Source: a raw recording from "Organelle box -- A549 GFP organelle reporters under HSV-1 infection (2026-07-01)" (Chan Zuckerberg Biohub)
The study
Live A549 human lung adenocarcinoma cells, each well carrying one GFP-tagged organelle marker, are filmed uninfected or with mCherry-tagged herpes simplex virus 1 (HSV-1) at MOI 3. For this marker there are 16 infected fields (well B5) and 9 uninfected fields (well A5).

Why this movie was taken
It is one infected field in a systematic imaging collection, not chosen for what it shows. Top left: GFP-tagged G3BP1, a stress granule marker, as a maximum projection that may not span the full cell depth. Top right: label-free phase, one plane. Bottom left: the virus's mCherry, which fills infected cells, one plane. Bottom right: Hoechst (DNA), one plane. There are 7 frames, at 0, 3, 6, 9, 12, 15 and 18 h after virus addition; 0.351 µm per pixel. Cells may move, divide or detach unseen between frames. Contrast is fixed, fluorescence has gamma 0.7, and the brightest parts can saturate. Bleaching, drift and focus are uncorrected. Fields of one well may overlap and are not independent replicates.

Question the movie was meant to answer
Do G3BP1 distribution, cell shape, nuclear DNA staining and viral mCherry signal change over 18 h after virus addition, and if so when and in which cells?

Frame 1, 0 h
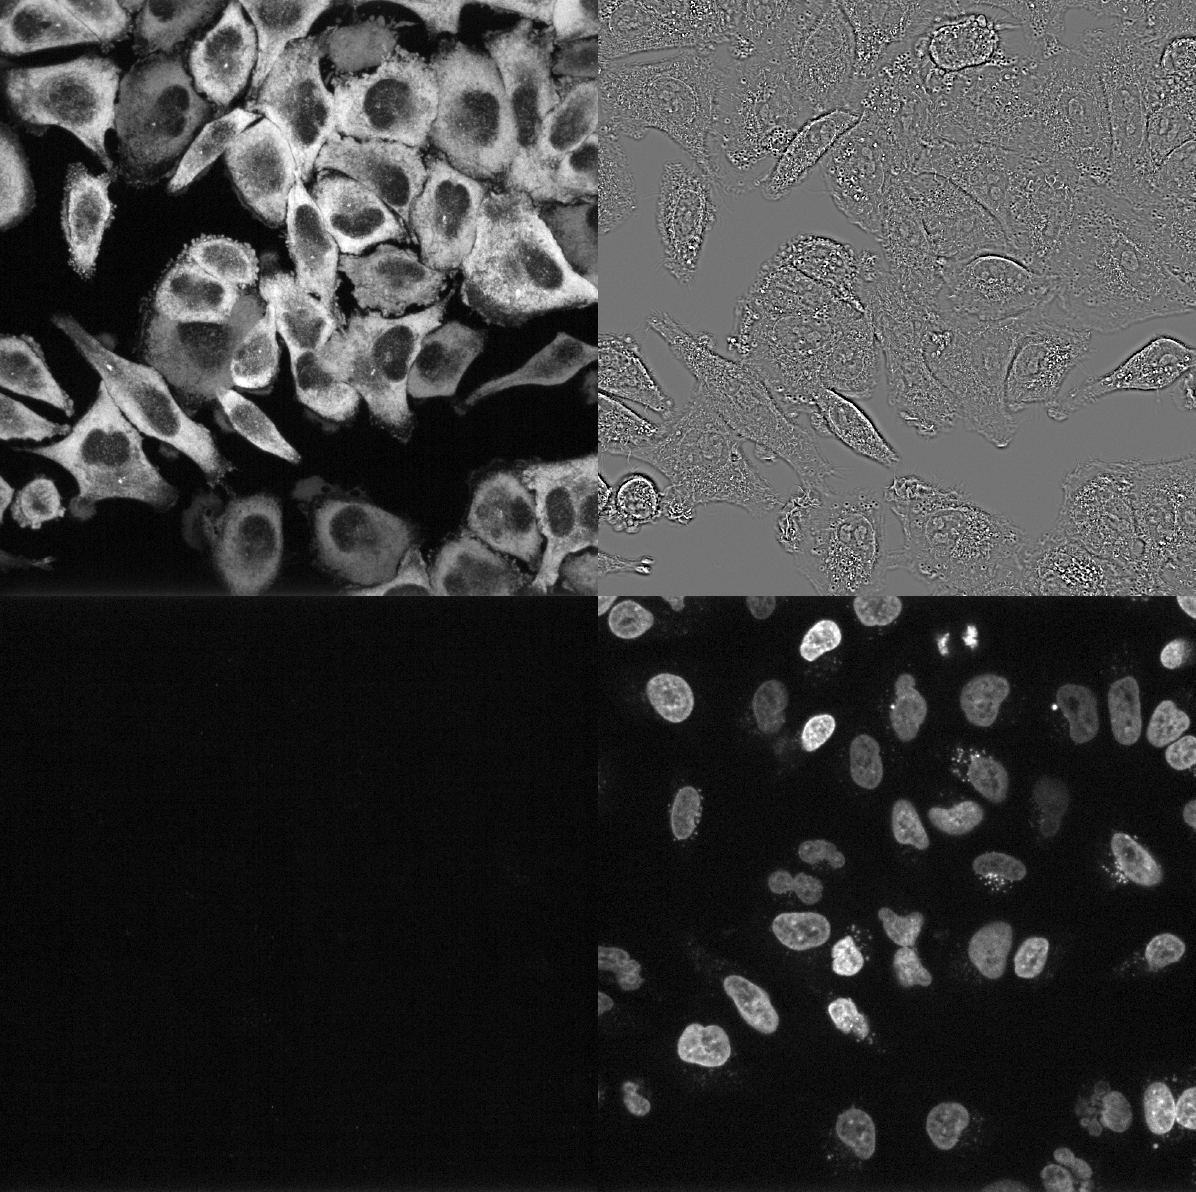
These A549 lung carcinoma cells carry GFP-tagged G3BP1, an RNA-binding protein that normally stays dispersed in the cytoplasm. When stress stalls translation, often through eIF2α phosphorylation, G3BP1 and untranslated mRNAs condense into stress granules. HSV-1 delivers its DNA to the nucleus, where viral genes are transcribed and the genome replicates. Its double-stranded RNA can activate the kinase PKR, which phosphorylates eIF2α, but work elsewhere shows that viral proteins such as ICP34.5, Us11 and vhs restrain this response. The experiment therefore asks whether infection makes granules or the virus keeps G3BP1 dispersed, while mCherry reports viral gene expression.

At virus addition the cells look largely unstressed. G3BP1 fills the cytoplasm and is mostly excluded from the nuclei, with only a few small bright spots in some cells and no widespread granules. Its level varies between cells, probably through unequal expression. Viral mCherry is essentially absent, as expected before viral genes are expressed. Most cells are spread and attached, and one rounded cell holds two compact DNA masses, probably separating chromosomes in late mitosis. Most nuclei have textured interphase DNA, but several are lobed or fragmented, so such shapes already exist before infection could cause them. Hoechst-stained specks beside some nuclei are also present from the start, their origin unclear.

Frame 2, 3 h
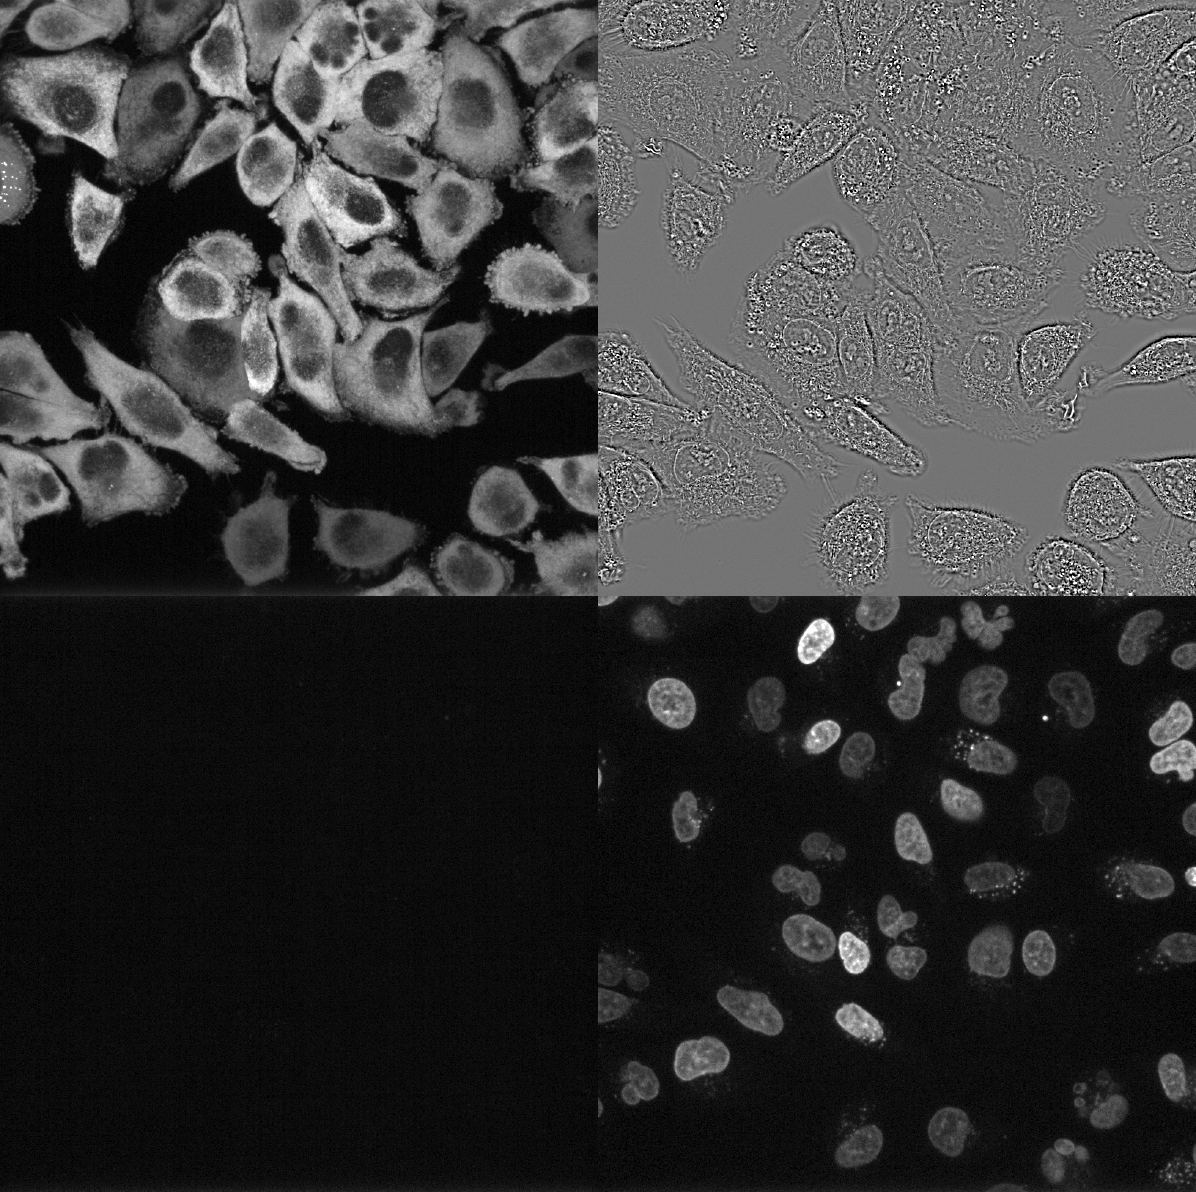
Three hours after virus addition, most cells still keep G3BP1 dispersed in the cytoplasm, so there is no field-wide stress granule response. One cell at the left edge is the exception: its G3BP1, smooth at virus addition, now includes a cluster of bright, round spots, probably stress granules. Viral mCherry remains undetectable there and elsewhere, so the spots cannot be tied to infection. Virus may already have entered, with too little mCherry made or matured to see.

Several cells have knobbly edges or fine, spike-like projections. Some had them at virus addition and others, including the spotted cell, have gained them, but the cells together still cover as much of the dish as before. Uninfected fields spread over the same three hours, so the lack of spreading here could be an early effect of infection, although field differences may contribute. G3BP1 signal falls about 13%, against 6–9% in two uninfected fields, so bleaching could explain much of it.

The dividing cell has apparently given two neighbouring daughters with multilobed nuclei. Faulty chromosome segregation or nuclear reassembly probably produced these shapes, supporting an origin for lobed nuclei that need not involve the virus.

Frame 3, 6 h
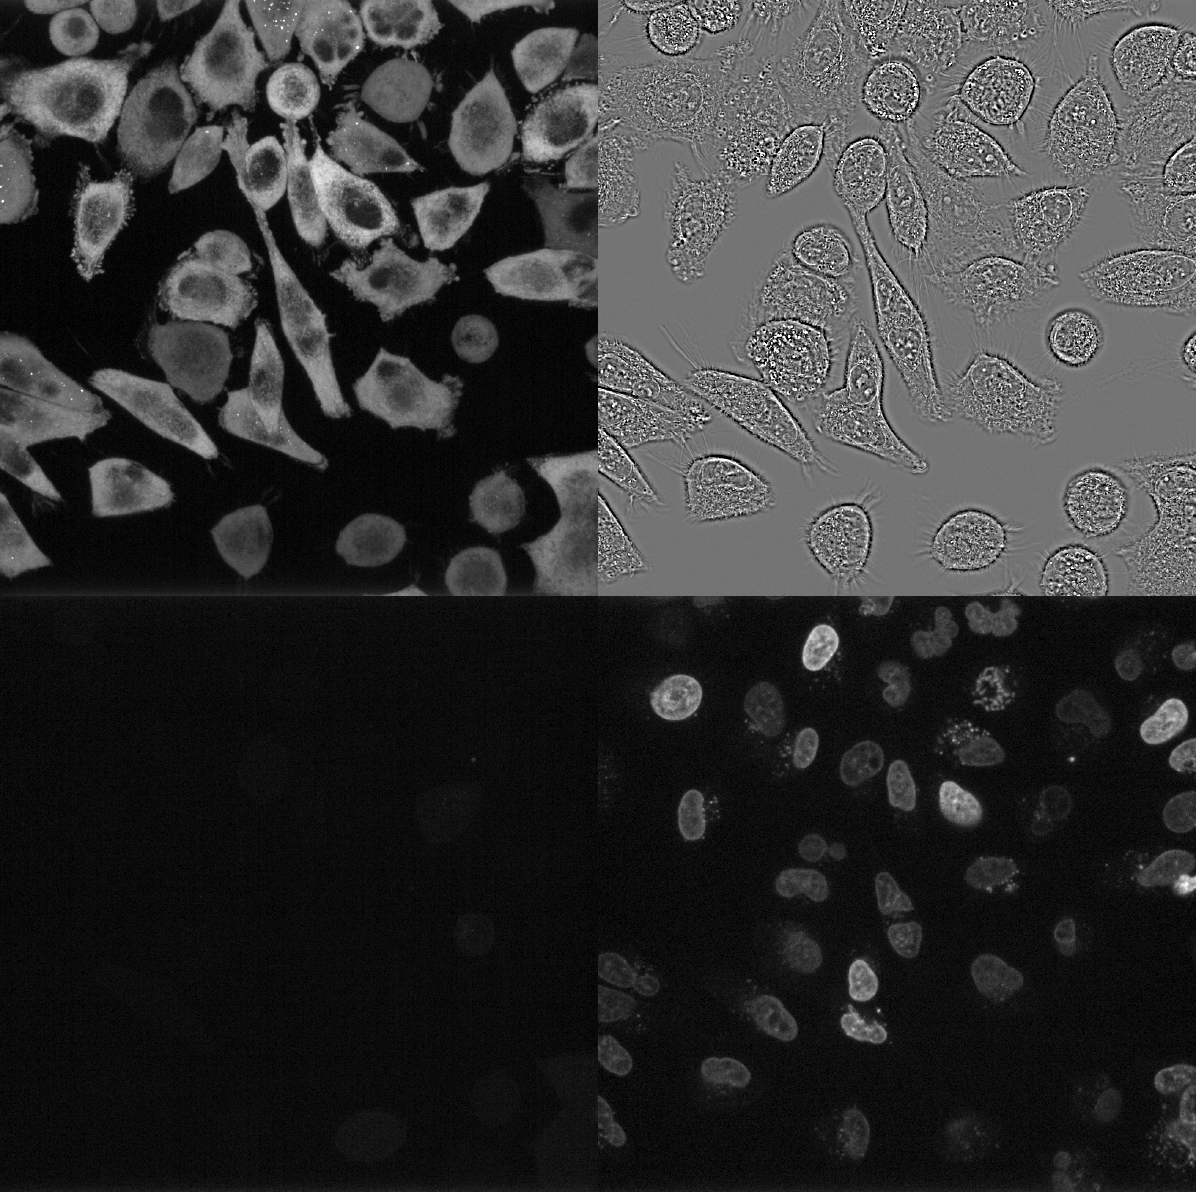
By 6 h some cells are probably making viral protein: mCherry rises just above background in a handful of cells, including a small rounded cell in the centre-right, whose DNA already forms a ring, and an oval one near the bottom. Expression is uneven, as expected if entry and viral gene onset vary from cell to cell.

Many cells have also retracted and rounded, opening gaps in the formerly crowded central group: cell coverage falls from about 73% to 55% of the field. Uninfected fields keep spreading over the same hours, so early infection is the likelier cause than imaging, although many retracting cells show no detectable mCherry. One round cell near the top is different: its clumped, condensed chromosomes show that it is in mitosis.

G3BP1 also loses much of its nuclear shadow. Nuclear signal rises from about 0.3 to 0.6 of the surrounding cytoplasm, while uninfected cells stay near 0.2–0.3. Thicker cytoplasm projected over the nucleus probably contributes; G3BP1 entry is possible.

G3BP1 spots appear in several more cells, including the pair at the left, and are probably small stress granules. The clearest mCherry-positive cells keep G3BP1 smooth, which would fit viral suppression, though so few dim cells cannot establish it.

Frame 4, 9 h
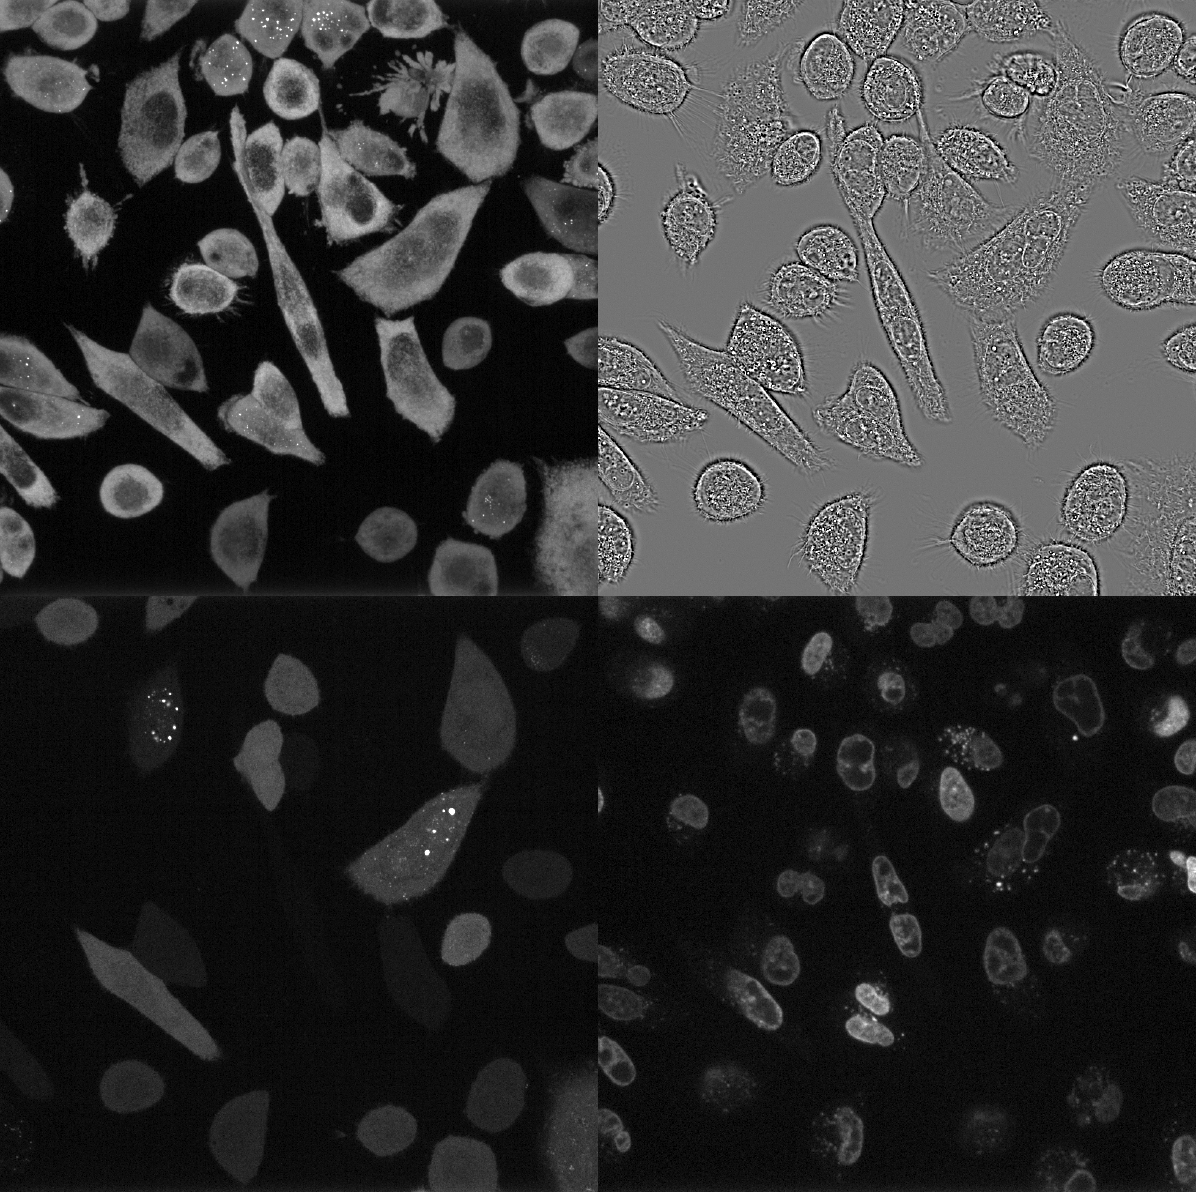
Viral gene expression has now spread widely: mCherry fills many cells, including the rounded and oval ones that were barely positive at 6 h. Two spread cells have bright mCherry foci, most within the nuclear outline and many along its edge, and two cells nearer the field's margins have fainter ones. They may be viral assemblies or protein aggregates. Several positive cells' nuclei now have a DNA rim around a darker interior. This fits HSV-1 replication compartments pushing host chromatin outward, as shown in other infected cells [PMC6832731], though nothing here labels viral DNA.

G3BP1 spots are most numerous in a few cells near the top without detectable mCherry, while most positive cells keep G3BP1 smooth. This strengthens the case for viral suppression, but a weakly positive cell at the lower right has spots, so the separation is incomplete.

The large mCherry-positive cell at centre-right holds two nuclei where two cells lay at 6 h, only one of them detectably positive. mCherry now runs continuously around both nuclei but only one is rimmed, as expected if an infected cell fused with a neighbour at an earlier stage. Rounding is not one-way: some cells contract further while others re-spread. The mitotic cell near the top is now two small rounded bodies with branching retraction fibres, probably its daughters.

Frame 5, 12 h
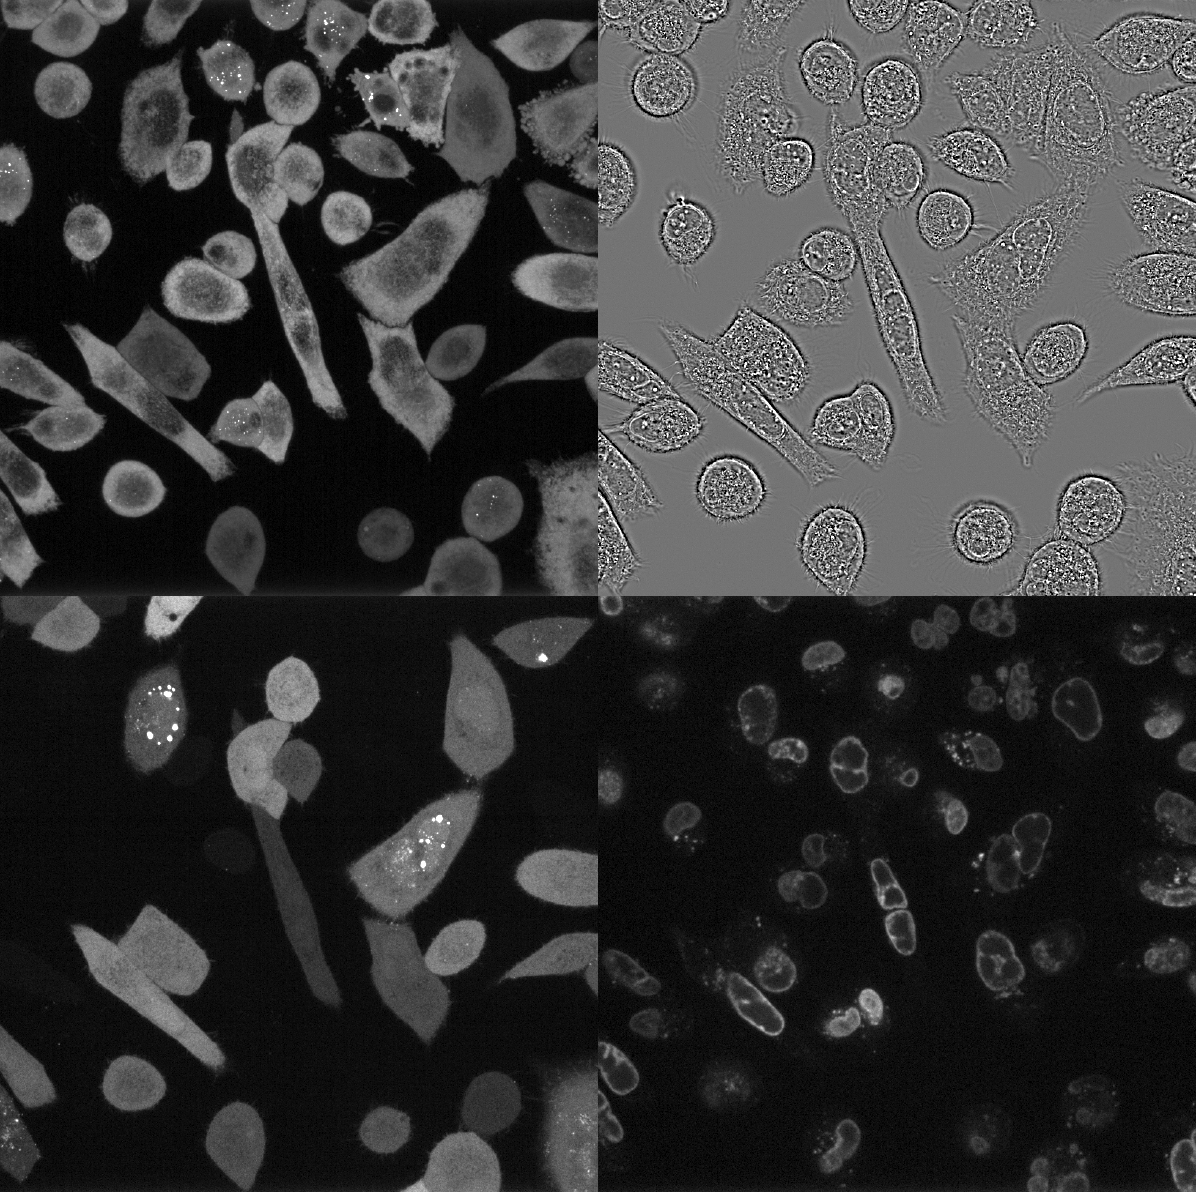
Viral gene expression has intensified and spread: the long spindle cell in the centre, barely mCherry-positive at 9 h, is now clearly positive, and most earlier positives are brighter. The foci in the two spread cells have grown or multiplied, many hugging the nuclear rim, and foci are now plain in other cells, including a spindle cell at the upper right and one at the lower left, as expected if viral assemblies or protein aggregates keep accumulating. The central spindle cell's two nuclei, and those of several other positive cells, show sharper DNA rims around darker interiors, strengthening the case that replication compartments displace host chromatin. The second nucleus of the binucleate cell is changing too, as expected if it now shares the infected cytoplasm.

G3BP1 spots remain concentrated in cells with little or no mCherry, while strongly positive cells mostly stay smooth. The weakly positive cell at the lower right has fewer spots, consistent with viral suppression, although ordinary granule turnover could do the same. Cell shape tracks mCherry level poorly: some strongly positive cells stay spread, while an mCherry-negative cell in the upper centre has rounded.

The two daughters near the top have spread. Both lack detectable mCherry, one carries bright G3BP1 spots and the other few, and both have irregular or fragmented nuclei, probably from an abnormal division.

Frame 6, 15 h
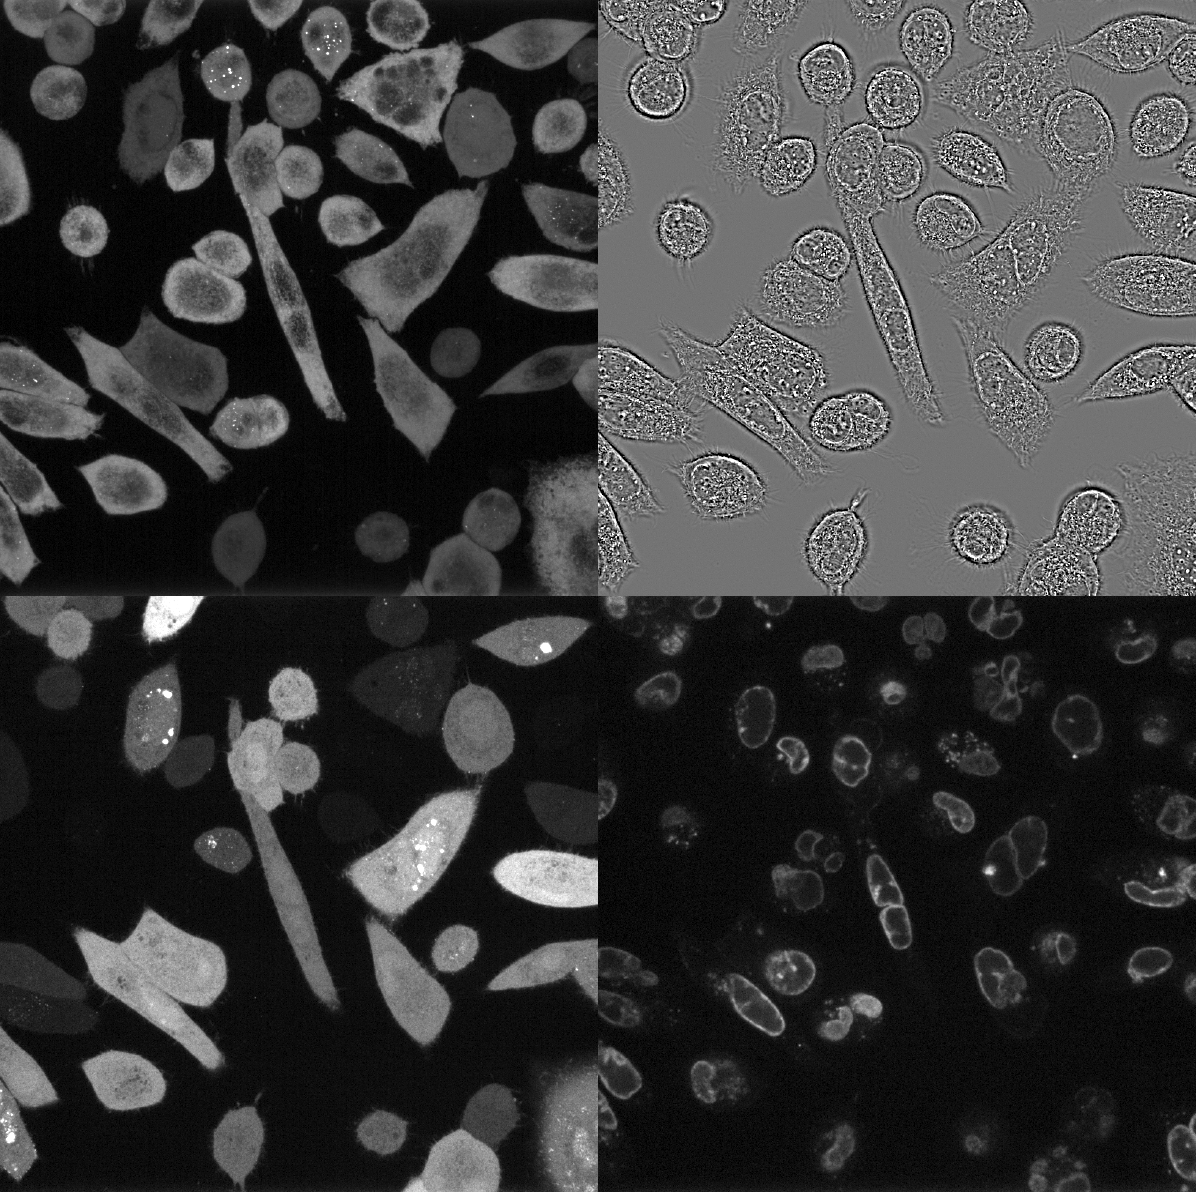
Viral gene expression is reaching late starters, whose G3BP1 granules behave differently from cell to cell. The left-edge cell and the two daughters near the top had no detectable mCherry at 12 h; both sites are now faintly positive, and their G3BP1 is smooth or nearly so. This sequence fits viral suppression, but two observations limit it. A cell at the right edge keeps its spots as its mCherry rises, as does a faintly positive cell at the left, and a cell at the top edge has lost its spots before clear mCherry appears. Granules can therefore outlast viral onset or disassemble before it. Spots also persist in mCherry-negative cells near the top and in the lower-centre pair.

The two daughters now look like one multinucleated cell, with several nuclear gaps in shared cytoplasm. They may have fused, or their division may have failed to complete.

Earlier positives mostly brighten, and a small central cell gains mCherry foci. G3BP1 dims abruptly in some positive cells: in one spread cell at the upper left it falls about 40% in three hours, and its nuclear shadow disappears although it stays spread. Uninfected fields hold their G3BP1 signal over this interval, so bleaching alone is unlikely; viral host shutoff could prevent its replacement. Shape still varies: one positive cell rounds while another spreads.

